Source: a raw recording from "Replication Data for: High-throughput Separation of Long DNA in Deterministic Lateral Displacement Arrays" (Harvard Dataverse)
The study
The authors push stained, purified DNA by pressure through PDMS micropillar arrays (deterministic lateral displacement: each pillar row is slightly shifted, so large objects may be steered sideways while small ones follow the flow). They test how DNA length, concentration and flow speed affect its sideways position. There are no cells.

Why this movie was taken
It is one of a set filmed at the array inlet and outlet at several pressures, so that DNA positions across the channel can be compared. This one is the inlet at 100 mbar (mean speed in the gaps about 640 µm/s). The sample mixes phage lambda DNA (48.5 kbp, 24 µg/mL) and phage T4 DNA (166 kbp, 8 µg/mL), fed along one side next to DNA-free buffer. Grey is YOYO-3 on lambda DNA (Cy5 filter); T4 was filmed separately. Pillars are unstained; pitch about 18 µm, gaps 2.8 µm, row shift 1/50. Flow is bottom to top (inferred). Widefield, 10x, 1.6 µm/pixel; 148 frames, 101.7 ms apart, about 15 s, exposure 100 ms. Moving DNA is motion-blurred, pattern motion may be aliased, and single molecules are not expected to be resolved. When flow started is unknown.

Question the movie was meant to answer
Where across the array does the lambda DNA enter at this pressure, how wide is its stream, and does it change during the recording?

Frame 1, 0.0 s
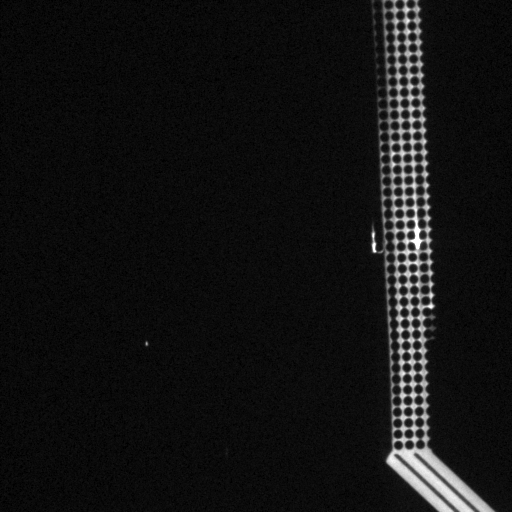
The system is a crowded DNA solution being pressed through pillars. Each lambda molecule is a flexible coil, probably around a micrometre across, which Brownian motion keeps rounded and shear in the 2.8 µm gaps can stretch. In deterministic lateral displacement, objects large enough to be bumped by the pillars follow the tilted columns, while smaller ones zigzag with the flow and cross one column about every 50 rows. A coil can deform and overlap its neighbours, so speed and concentration may change its path. This inlet view sets the starting position for comparison with the outlet.

Lambda DNA already fills the feed channel and enters in a stream three columns wide, about 60 µm, lying against the unstained side wall on the feed side; loading preceded the recording. About ten rows in, that wall steps outward by one column and DNA fills the added space, so this gain reflects the device and not DNA crossing columns. The opposite edge, beside dark buffer, is the one that can report the DNA's path. There the outermost lane stays well filled to roughly row 28 and is nearly empty beyond, which a single frame cannot explain.

Two intense deposits, probably entangled DNA snagged on pillars, taper downstream as if combed by flow. One lies outside the stream, joined to its edge by a thin strand. YOYO-3 shows lambda only, so T4 is unseen here.

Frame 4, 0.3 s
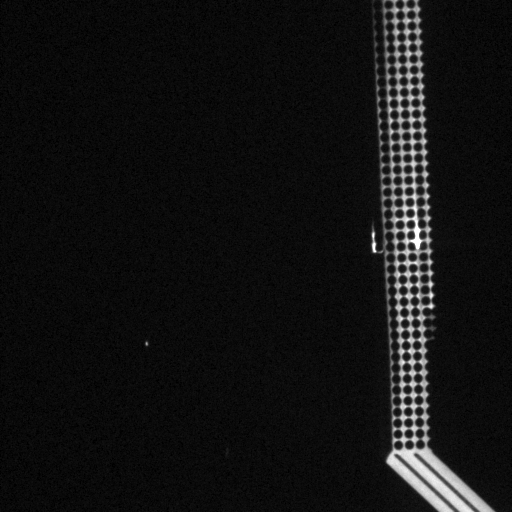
Lambda DNA is visibly being carried downstream. The filled part of the outermost lane, beside the buffer, has pushed its leading end about seven rows further into the stretch that was nearly empty at 0.0 s. That is roughly 400 µm/s of forward travel, a direct sign of flow away from the feed channel. The lane was therefore carrying a DNA-rich patch behind a DNA-poor one, so its abrupt fading at 0.0 s was a passing state and not only a fixed loss of DNA along the array.

The stream otherwise keeps its columns, and the inner lanes, where every gap averages many molecules, change little. The buffer boundary stays sharp across the flow because a free lambda coil (about 0.5 µm²/s from other work) would wander only around half a micrometre in 0.3 s; the patch probably reflects a small shift in how DNA and buffer shared this lane upstream.

Both deposits and the thin side strand stay in place and do not visibly lengthen, which strengthens the idea that DNA is caught on pillars, with drag holding the tails downstream.

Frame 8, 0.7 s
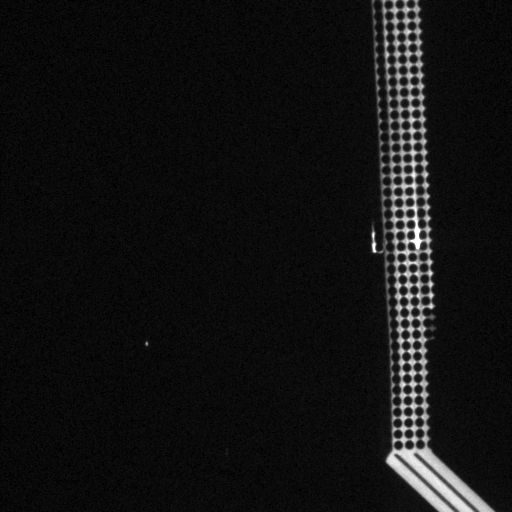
The DNA-rich patch in the outermost lane has run on downstream, so that this lane is now filled to the end of the view, while a poorer stretch follows behind it about ten rows from the inlet. A similar rich patch has crossed the downstream half of the next lane inward. The stream edge therefore carries DNA in successive richer and poorer lengths, many rows long, although the columns it occupies have not changed.

Because the patches lie in the lanes nearest the buffer, the share of DNA and buffer entering these lanes probably varies slightly in time, and flow then carries each variation along. Some molecules may also be following the pillars while others cross inward, but a moving patch by itself does not separate these paths.

Both deposits remain anchored. The lane just beyond the inner one has brightened by a few percent, which could be loose strands, DNA shed from the tangle, or a richer length of the stream passing by.

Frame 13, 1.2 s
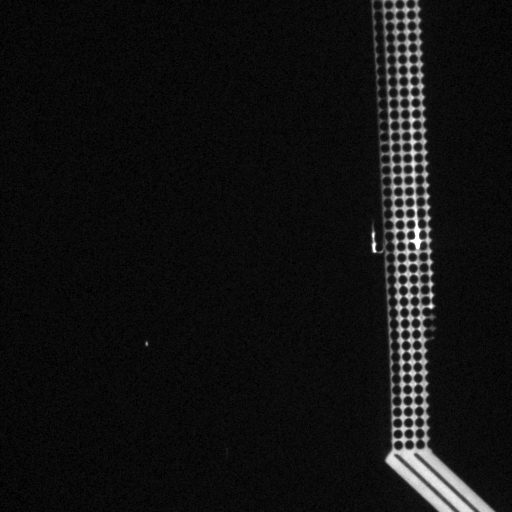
The rich patch is now leaving the far end of the outermost lane and a DNA-poor length has taken its place around rows 20 to 30. It probably crossed the view in well under two seconds, because the buffer-side DNA moves at more than 20 rows per second. My estimate from the quoted gap speed, a mean forward speed about a third as large for round pillars, would give only some six rows in this half second; the edge of the stream is evidently faster than that average.

The brightening beyond the inner deposit has also moved: it now lies several rows downstream of the tangle, advancing more slowly than the edge lanes. A strand flexing in place would not travel, so this is loose DNA or a richer length of solution carried by the flow. Whether the tangle released it or only delayed it cannot be told. The deposit's bright core and the strand at the outer deposit hold their shape.

The columns occupied by the stream are unchanged, so the feed still divides the array in the same place.

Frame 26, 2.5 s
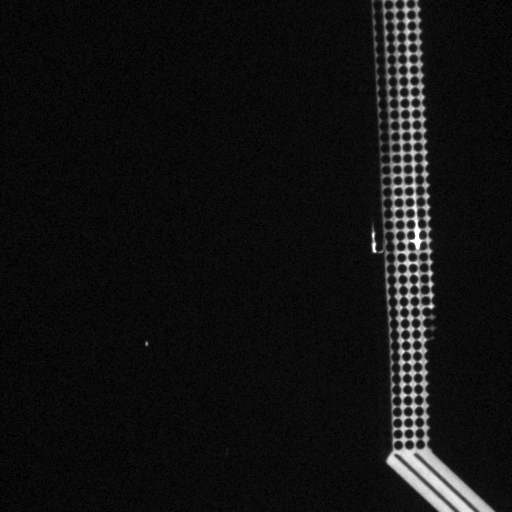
Lambda DNA travels at different speeds across the stream. Rich and poor lengths pass along the outermost lane at about 430 µm/s, along the next two at about 300 and 260 µm/s, and along the two lanes nearest the side wall at only about 210 µm/s. Crowded DNA probably makes the solution more viscous than buffer, so under one pressure gradient the diluted edge would flow faster than the full interior; drag from the side wall may add to this. The whole view is thus refilled in under two seconds at the edge but in about 3.4 s near the wall.

The faint patch beyond the inner deposit has crossed the rest of its lane and is reaching the end of the view, so it moved with its lane. Both large deposits stay anchored.

At the wall step, the dim spots in the recess are steady, as expected for slow fluid or trapped DNA in a pocket beside the wall. The isolated speck in the buffer also stays put despite the flow, so it is probably stuck material.

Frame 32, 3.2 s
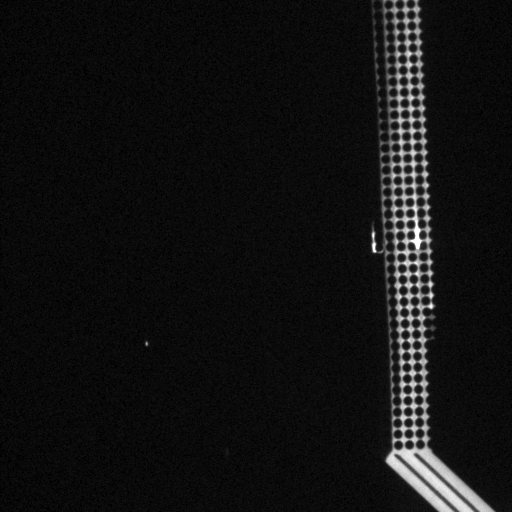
DNA is shifting between lanes in the downstream half of the stream. Beyond about row 25 the second lane from the buffer has become poorer while the third has become richer over the same rows. DNA displaced sideways, toward the wall, would produce this exchange, and buffer-rich fluid entering the second lane would dilute it. The change begins a few rows past the level where both deposits sit, so flow diverted around the inner tangle is one possible cause.

At the edge, a short rich length has moved from around row 14 to beyond row 20, with a poorer one behind it, so the outermost lane's fainter look at its far end is another passing trough.

I estimate that lambda at 24 µg/mL amounts to about one coil per 2 µm³, roughly half the concentration at which lambda coils start to overlap (50 µg/mL, PMC6465312); the longer T4 adds to the crowding. Each gap's brightness therefore averages many molecules, and a rich or poor patch means a change in the local mix, not a few single coils.

Both deposits stay anchored without growing, and the wall recess is unchanged.

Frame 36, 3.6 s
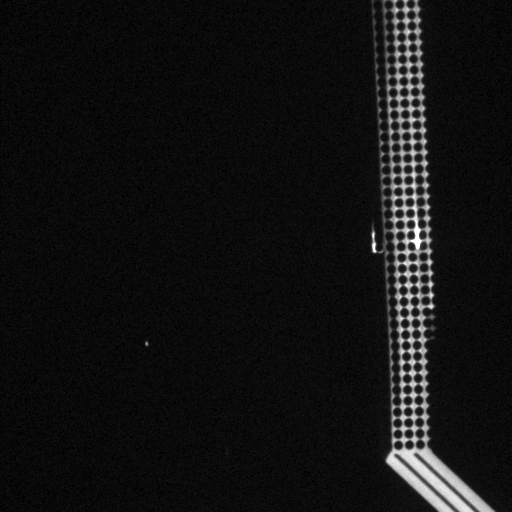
The poor length in the second lane has moved on to the end of the view and a rich one follows it, so the dilution seen at 3.2 s was carried away with the flow. The outermost lane is filled again over rows 24 to 32, which likewise shows passing lengths of solution and no lasting loss of DNA.

Averaged over these patches, the buffer edge tests the path. With a row shift of 1/50, fluid should drift about 0.8 of a column relative to the pillars over the roughly 41 rows in view. At entry the outermost lane holds about half as much DNA as a full lane, so fluid crossing alone should have emptied it after about 25 rows, and buffer should then start diluting the next lane. The second lane does begin to dim at about row 22, which supports much of the DNA moving with the flow. Yet the outermost lane still carries DNA to the end of the view, so some coils may be held in their column by the pillars, or blurred outward by diffusion.

Both deposits stay anchored, with no sign of growth.

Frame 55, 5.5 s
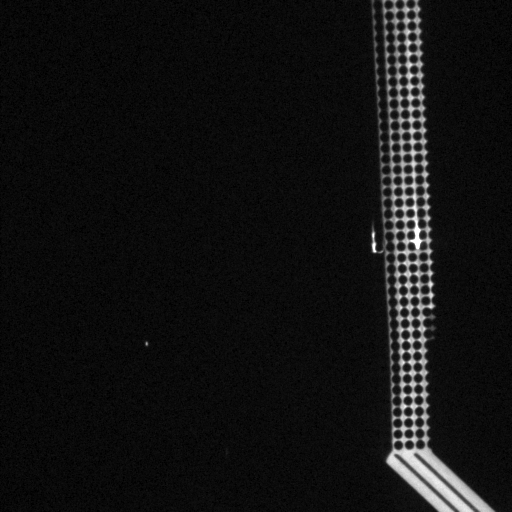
The stream's edge and one inner lane both carried new rich lengths through the view while the columns it occupies stayed the same. A broad rich length entered the outermost lane around 3.6 to 4.7 s, and the far end of that lane is now well filled.

Beyond the inner deposit, the lane brightened by a few percent at about 4.5 s, and this patch then moved about a dozen rows in roughly a second, close to its lane's usual speed. This is the second such patch. It is too faint and diffuse to be called a fragment, so either the tangle sheds a little loose DNA or it briefly holds back the DNA passing it.

The longer interval says more about trapping. If the channel is around 10 µm deep (a guess), several thousand lambda molecules should pass through each fully loaded gap every second. Yet neither deposit's outline grows, so net capture must be rare; the inner core is too bright for a change inside it to be seen. Local blockage cannot be excluded, because the second and third lanes fluctuate more strongly just downstream of the tangles' level.

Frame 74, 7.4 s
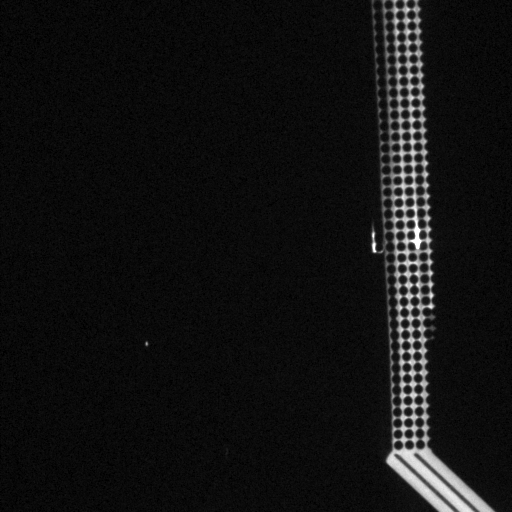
The edge of the DNA stream keeps fluctuating while its columns stay fixed. Between about 6.3 and 7.1 s a poor length followed by a rich one ran down the outermost lane at its usual speed. Now the second lane has become poorer from about row 23, and the third richer beside it, as at 3.2 s.

These coils are probably under strain. Shear in the gaps should be a few hundred per second, while lambda takes roughly 0.1 s to relax (from other work), about the time it needs to travel one row, so coils may reach the next gap still partly stretched. In lambda DNA well above overlap, stored elastic stress drives waves through pillar arrays, but at much faster flow relative to relaxation, by a factor of at least about ten (PMC10603618). The irregular patches here are therefore more likely to come from uneven sharing of the lanes at the inlet or around the tangles, though weak elastic effects are possible.

Diffusion over one transit should move a coil about 1 to 2 µm. In the 2.8 µm gaps that could blur the boundary between lanes, but not shift it in one direction, so flow probably carries the DNA across. Both deposits stay anchored.

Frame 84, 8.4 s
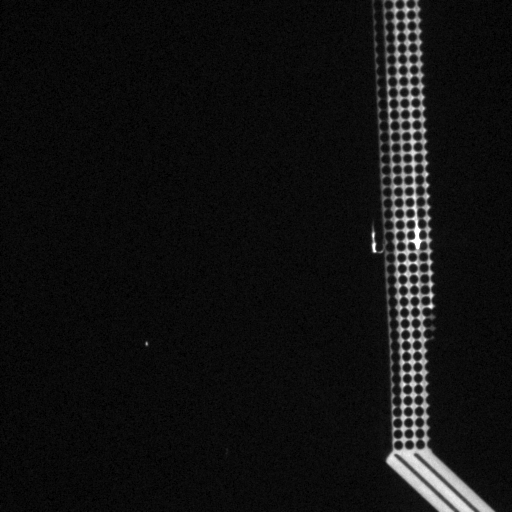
The sideways exchange that began around 7.3 s has travelled through the downstream half of the view. The poor length in the second lane and the rich one in the third moved together for about a dozen rows at roughly 220 µm/s, and the second lane is now richer again behind them. Moving side by side at one speed, they behave like one displaced parcel of solution: DNA pushed toward the wall, with more dilute fluid in its place. The parcel appeared a few rows past the level of the tangles and did not come intact from the feed, which favours a disturbance inside the array.

The inner deposit keeps its anchor point. The outer deposit's side strand keeps its bent shape across the lane, suggesting that the DNA is held at both ends rather than trailing freely. T4 molecules, being over three times longer, might hook on pillars more readily and form part of these tangles, but the lambda label cannot test that.

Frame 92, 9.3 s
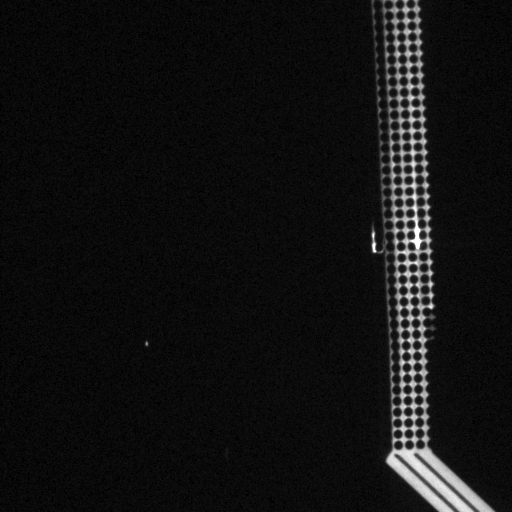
A broad DNA-poor length now occupies the outermost lane from about row 5 to row 25, having entered over the last second, while the interior lanes are close to their usual level. The buffer has probably taken a slightly larger share of this boundary lane for a while. The stream still keeps its columns.

The anchored deposits can be judged by their length. A fully stretched lambda molecule is about 16 µm long, perhaps 20 µm with dye (from other work), but the bright parts of both deposits span roughly 40 µm along the flow, with fainter tails beyond. No single lambda molecule could do that, so many must be entangled or bundled end over end, probably pulled straight by drag. The side strand, about 15 µm across its lane, is within reach of one stretched lambda, though its visibility suggests a bundle. Neither tangle visibly gains or loses DNA, so their anchors withstand the drag at this pressure.

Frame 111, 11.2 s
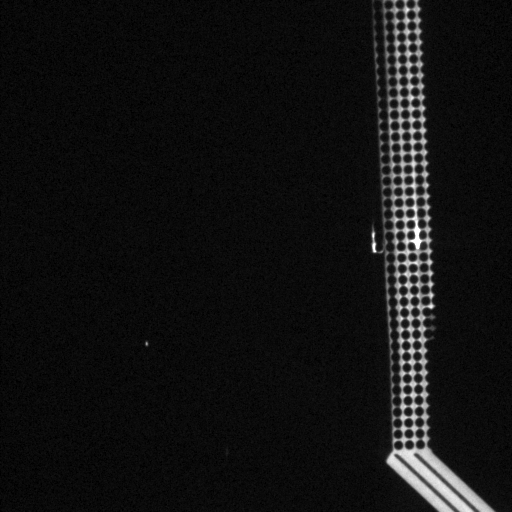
Poor and rich lengths keep running through the buffer-side lanes: between about 9.5 and 10.6 s the downstream half of the second lane passed a poor length and then a rich one, and a new poor length is just entering the outermost lane. The stream's columns are unchanged.

The anchored DNA serves as a bleaching check. Passing molecules are lit for at most about 3.5 s while crossing the view, whereas the side strand and the stuck speck have been lit throughout and have faded by only a few percent. Bleaching is therefore too slow to explain the downstream dimming of the outer lanes. That dimming is strongest in the outermost lane, clear in the second, weaker in the third and slight beside the wall, a gradient that fits buffer replacing DNA from one side.

The outer tangle sits in DNA-free buffer, with no visible supply feeding it now. In a companion recording listed at 1000 mbar the lambda stream reaches one column further and runs over a tangle at this same site, so its DNA was probably caught when the stream was wider. It is not a guide to the present stream edge.

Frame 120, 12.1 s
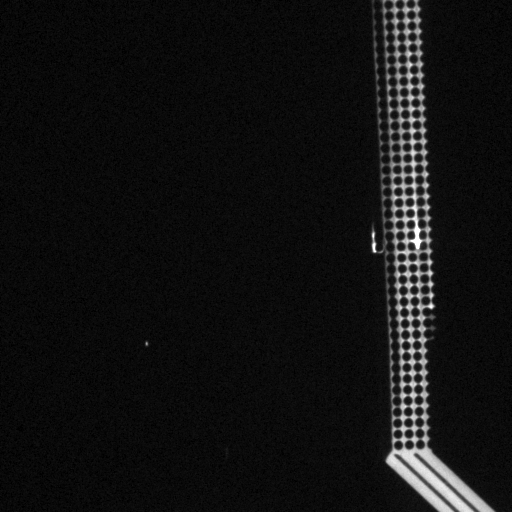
The poor length that was entering the outermost lane has advanced to about rows 8 to 24, and a rich length in the second lane has run out of the view. Both deposits remain anchored.

The DNA that persists in the outermost lane matters because of coil size. The usual formula for rigid spheres (given in PMC5827740, fitted to larger row shifts than this one) puts the bumping threshold for this array near 0.6 µm, whereas a relaxed lambda coil is roughly 1.4 µm across (from other work). A rigid object that large should follow the columns. Instead, the outermost lane loses most of its DNA within 40 rows and the next lane starts to dilute after about 22, so much of the lambda DNA probably deforms enough to cross with the flow. The DNA that still remains in the outer lane, long after fluid crossing should have emptied it, could be a minority that is bumped; diffusion between lanes could leave a similar remnant. The outlet comparison is needed to decide.

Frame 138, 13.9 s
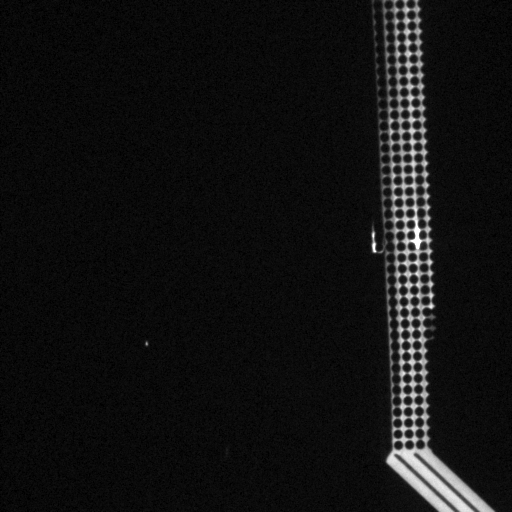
The buffer side of the stream has lost some DNA slowly, beneath its passing patches. Compared with the first few seconds, the outermost lane is on average about a tenth dimmer and the second lane slightly dimmer, while the lanes beside the wall and the feed channel are nearly unchanged. Bleaching would affect them all, so the boundary has probably edged toward the wall by a small part of one lane. Patches continue as well: the far end of the outermost lane is poor at this moment.

This boundary says something about the forces dividing the channel. Where two streams flow side by side, their widths depend on feed rates and viscosities. Crowded DNA probably makes its stream more viscous than buffer, as the slower interior also suggests, so a small drift in DNA concentration or in either feed could move the edge this much. Pressure matters more: in companion recordings at 1000 and 3000 mbar, DNA enters about 80 µm wide, one column more than here. Outlet positions at different pressures should therefore be judged against each inlet, because the starting width itself changes. Both tangles stay anchored.

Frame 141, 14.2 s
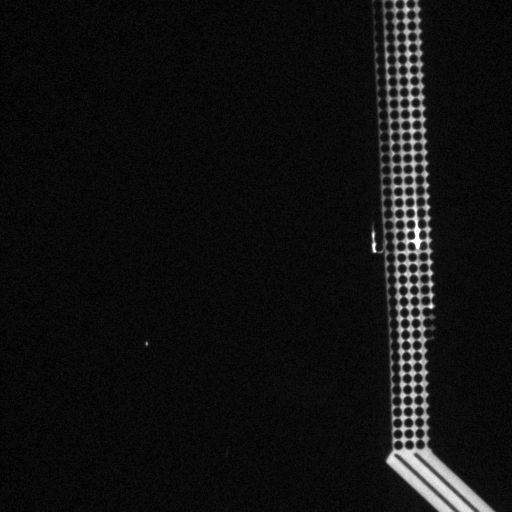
Even over this third of a second the edge DNA moves clearly: a rich length in the outermost lane has advanced from about rows 8–16 to rows 16–24 with a poor one behind it, and a rich patch in the second lane has gone from about row 30 to row 36.

At this scale, inertia is negligible (I estimate a Reynolds number near 0.002), so the flow follows the applied pressures almost at once, apart from any slow give in the PDMS or tubing. An unequal pressure change between DNA and buffer should shift the boundary first where the two streams meet, and the disturbance would then travel downstream with the DNA. Something like this does occur on a small scale: brightness at the corner where feed and buffer meet has varied throughout, and the first rows of the outermost lane have followed it a fraction of a second later. Part of the patchiness therefore starts at the inlet, from unsteady feeds or from an unstable junction. The link weakens downstream, so further disturbance arises within the array.

Both tangles keep their anchors and shape.

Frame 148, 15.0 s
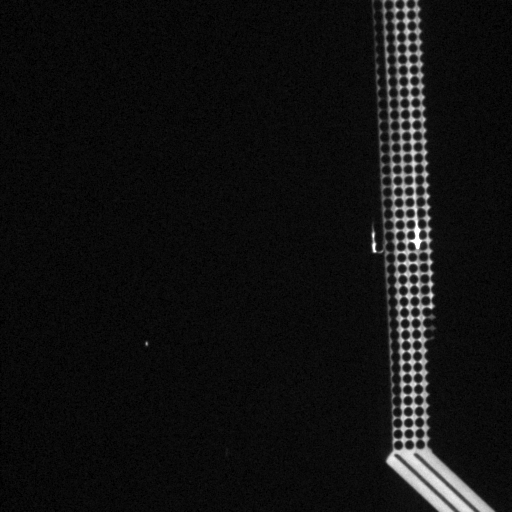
The lambda stream ends the recording in the same columns as it began, with a new poor length entering the outermost lane. At this pressure it enters three columns wide against the side wall on the feed side, about 60 µm, and widens to about 75 to 80 µm, four columns, where the wall steps outward. Companion T4 recordings of this inlet, in which the array is faintly visible, give a total width of about 0.52 mm, so lambda enters over roughly the first 11 to 12% of the array.

The position is stable over 15 s, but the boundary is not motionless. Rich and poor lengths travelled along the buffer-side lanes throughout, and these lanes became slightly poorer in DNA overall. The interior and wall lanes hardly changed, so the effect stays within a lane or two of the buffer. In 15 s the DNA was replaced about four times near the wall and eight or nine times at the edge.

Both tangles stay anchored. The dimming buffer side still fits lambda moving mostly with the flow. The outlet comparison is needed to test that.

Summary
Pressure drives a crowded solution of flexible lambda DNA coils through the pillars beside DNA-free buffer. DNA already filled the feed channel and array at 0.0 s, and the YOYO-3-labelled stream kept the same columns to 15.0 s. Inside that fixed outline it was not steady: DNA-rich and DNA-poor lengths, many rows long, travelled downstream throughout, strongest in the two lanes nearest the buffer. The first was the clearest, a rich length that filled the far end of the outermost lane between 0.0 and 0.7 s. These patches show the flow direction and give the speed: about 430 µm/s at the buffer edge, 300 and 260 µm/s in the next two lanes, and 210 µm/s near the wall. The DNA was therefore replaced about four times near the wall and eight or nine times at the edge.

On average the buffer-side lanes dim downstream. This fits many coils deforming and crossing columns with the flow, as the 1/50 row shift predicts, although some DNA persists in the outermost lane. The column gained about ten rows in is a step in the side wall, present in every recording of this inlet. Two tangles, probably DNA snagged on pillars, stayed anchored without visible growth. Faint patches moved away beyond the inner one after about 0.7 and 4.5 s.

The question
At 100 mbar, lambda DNA enters against the side wall on the feed side, in a stream three columns wide, about 60 µm, growing to four columns, about 75 to 80 µm, at the wall step. The array is about 0.52 mm wide (from companion T4 recordings), so this is its first 11 to 12%. In companion recordings at 1000 and 3000 mbar the entry is one column wider.

The position holds for 15 s. Two changes stay within it: the travelling patches, and a slow loss of DNA on the buffer side (over 10% in the outermost lane, less in the next two, almost none near the wall), which bleaching does not explain. Whether that loss is a lasting drift cannot be told from 15 s. Start-up, T4's entry at this pressure and the final sideways displacement are not shown here.

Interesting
1. DNA moves about twice as fast at the buffer edge as near the wall (whole recording). Crowded DNA may thicken its own stream; wall drag is an alternative. The speed difference is clear, the cause uncertain. Track small beads across the array with and without DNA.

2. Patches begin partly at the corner where feed and buffer meet, since the first rows of the outermost lane follow its brightness within a few tenths of a second. Other patches arise inside: around 3.2 s and from 7.3 to 8.4 s the second lane became poorer while the third became richer, just beyond the level of both tangles. Diverted flow is plausible, and weak elastic effects are not excluded. Confidence is moderate for the events, low for the cause. Repeat in a clean device at several DNA concentrations.

3. The outermost lane starts about half full, so fluid crossing alone should empty it by about row 25, yet DNA remains at row 40. A minority of coils may be bumped; diffusion between lanes could look similar. Confidence is low. Track sparsely labelled lambda at high magnification with short exposures.

